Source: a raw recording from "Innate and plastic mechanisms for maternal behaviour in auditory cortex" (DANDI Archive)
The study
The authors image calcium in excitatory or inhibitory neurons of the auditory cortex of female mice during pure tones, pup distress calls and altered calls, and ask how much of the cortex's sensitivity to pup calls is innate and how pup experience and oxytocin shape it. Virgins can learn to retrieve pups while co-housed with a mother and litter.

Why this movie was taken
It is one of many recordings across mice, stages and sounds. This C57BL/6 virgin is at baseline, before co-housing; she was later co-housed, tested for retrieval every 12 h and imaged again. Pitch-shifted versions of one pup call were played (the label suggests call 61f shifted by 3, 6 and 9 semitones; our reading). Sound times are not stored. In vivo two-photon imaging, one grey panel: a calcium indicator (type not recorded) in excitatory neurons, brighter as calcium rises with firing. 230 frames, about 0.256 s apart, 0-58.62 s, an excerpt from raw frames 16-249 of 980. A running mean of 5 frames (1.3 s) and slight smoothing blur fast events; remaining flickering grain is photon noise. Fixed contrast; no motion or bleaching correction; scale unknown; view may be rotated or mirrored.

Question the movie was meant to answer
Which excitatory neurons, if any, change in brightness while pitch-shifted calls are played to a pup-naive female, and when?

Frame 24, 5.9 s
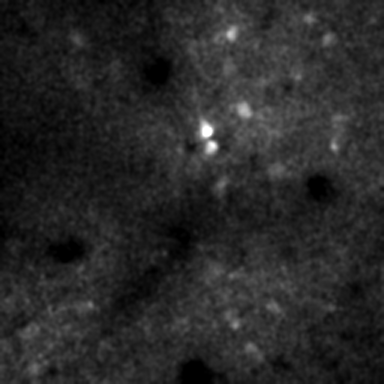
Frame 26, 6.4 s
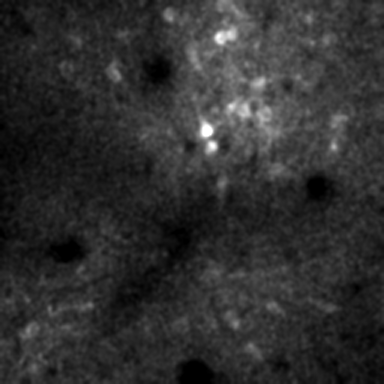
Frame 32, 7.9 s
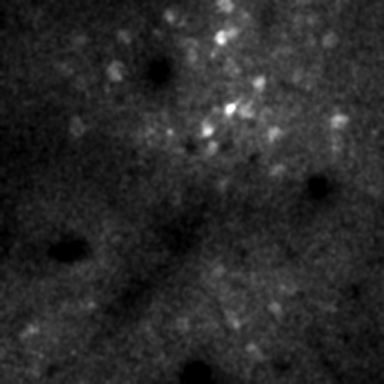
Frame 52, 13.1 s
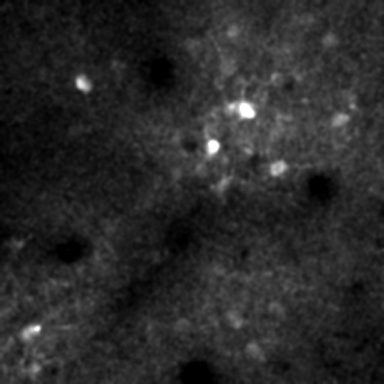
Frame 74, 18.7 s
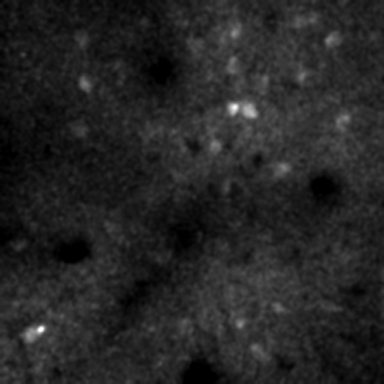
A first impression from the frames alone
A pup-naive auditory cortex patch is recruited on a strict 10.24 s schedule with a small repeating core of cells. Seen: haze peaks at 6.9, 17.2, 27.4, 37.6, 47.9 and 58.1 s, with the same few somata rising each time. From the notes: the same phase of a 40-frame cycle appears in other mice and in a later session of this one. Inference: these are sound responses present before any pup experience. It stays unknown whether they reflect hearing the call or a small movement triggered by it, and whether they are specific to calls.

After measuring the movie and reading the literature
Clocked sound responses in one auditory cortex patch
In one female mouse without pup experience, a patch of auditory cortex lit up at the same point of all six 10.24-second cycles filmed, most likely because sounds were played on that cycle, and about seven of the same cells joined in repeatedly.

The tests that would settle the cause cannot be run: there is no sound log, blank trial, tone recording or body video. What follows separates what is seen from what is inferred.

Seen: in one naive female, a patch of auditory cortex brightens in 6 of 6 cycles. Onsets are exactly 40 imaging frames (10.24 s) apart, and a free scan of periods also picks 40. The schedule is strict but the strength is not: four events raise the patch by 47-68%, two by 16-20%, and an unlocked rise at 13.3 s is about as large as those two.

A small core of cells repeats. By the first count, 9 of 53 patch cells answer at least five events, against 1 of 150 random spots. Because those cells were found partly in event frames, I tested the choice. Cells picked from quiet frames gave only 2 of 50. Cells picked on three events and scored on the other three gave 8-18 of 33-53 answering every held-out event, against 0-2 of 100 random spots, and seven cells passed all four splits. The core is therefore real, and most of its cells are probably dim at rest.

Image movement does not explain it. Two events came with a 1.7-pixel shift, but the others had almost none and event shifts were no larger than at other times. Five-frame averaging widens events and cannot create the period.

Repeats are uneven. Four of five other movies respond at the predicted phase, but 40 frames is the best period without prior knowledge in only three; NV60 naive prefers 53. One tempo-call movie shows nothing, although the test would have found a response half as strong as in NV60 naive. The later session of the same mouse shows the same patch, with one of nine core cells clearly responding again.

Inferred: sounds were triggered every 40 frames and a sound-responsive region answered. A sound-triggered twitch or arousal could contribute, because tones can evoke whisking that modulates auditory cortex cells (PMC13326863).

Not shown: that the response is specific to pup calls, or innate. Auditory cortex responding to sound in a naive animal is expected. The dataset's abstract already states that naive virgins respond to calls, and the nearest paper I opened reports naive auditory cortex cells activated by pup sounds (PMC5830453). The source paper could not be opened. What is left is a one-mouse description of a stable responding patch, a real but ordinary sensory response.

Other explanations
1. Sound-triggered twitch or arousal as the main cause: about 15-20%. For: tones trigger whisking that modulates a subset of auditory cortical cells (PMC13326863); two of six events come with a 1.7 px image shift; in NV60 naive 2-frame displacement is 0.14 px at events and 0.10 otherwise. Against: four events have almost no shift, event shifts are no larger than at other times in any of 6 movies (p=0.23-0.70), and the response is a patch. Body movement was not recorded.
2. Acquisition-clock artefact: under 3%. The change is local and cell-specific, and one movie lacks it.
3. Motion or focus shift: about 3%; the big first and last events had shifts of only 0.41 px.
4. Spontaneous rhythm: under 2%; the phase matches the frame count in other animals.
5. Core cells as haze or selection bias: rejected by held-out events with random-spot controls.

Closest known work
Nearest opened: PMC5830453 (passages). Same: cells in naive auditory cortex activated by pup sounds, more by calls in mothers. Differs: activity tagging and patch recordings under anaesthesia, no repeated imaging of one patch.
PMC11538960 (passages): two-photon responses of L2/3 auditory cortex cells to adult male syllables; 51% of cells sound-responsive at P20-21. Differs: young mice, other calls.
PMC13326863 (passages): tone-triggered whisking modulates auditory cortex cells; the movement rival.
PMC9905016 (passages): sound-evoked visual cortex activity explained by small movements.
PMC13321355 (passages) and PMC8387235 (passages): pup-call responses change with experience.
PMC7677212 (source): not opened; abstract only.
Left as new: only the description that, in one mouse, the responding patch keeps its place from baseline to first retrieval. That is expected of a sensory map.

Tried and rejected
Three-pitch reading of large/weak/large: 120-frame autocorrelation is 0.90-0.93 but the arrangement has p=0.2, and NV60 naive and the later NV43 session correlate best at 160 frames. Not claimed.
Stable core across sessions: only 1 of 9 core cells, near (231,107), clearly responds on all six later trials; several do not. Registration was coarse and depth may differ, so neither stability nor turnover is claimed.
Core cells from quiet-frame ROIs: 2 of 50, against the first count; resolved by held-out events.
Map comparison between mice: r=0.49 between NV43 and NV60 despite failed image registration (0.23), so smooth maps can match by chance.
Simple adaptation: events 1 and 3 are equal, so not a steady decline.
PROCESSING: averaging five frames widens events and moves onsets up to 2 frames early but cannot create a 40-frame period; there are no duplicate frames. The excerpt covers six of a possible 24 trials, so reliability over the whole recording is unknown.

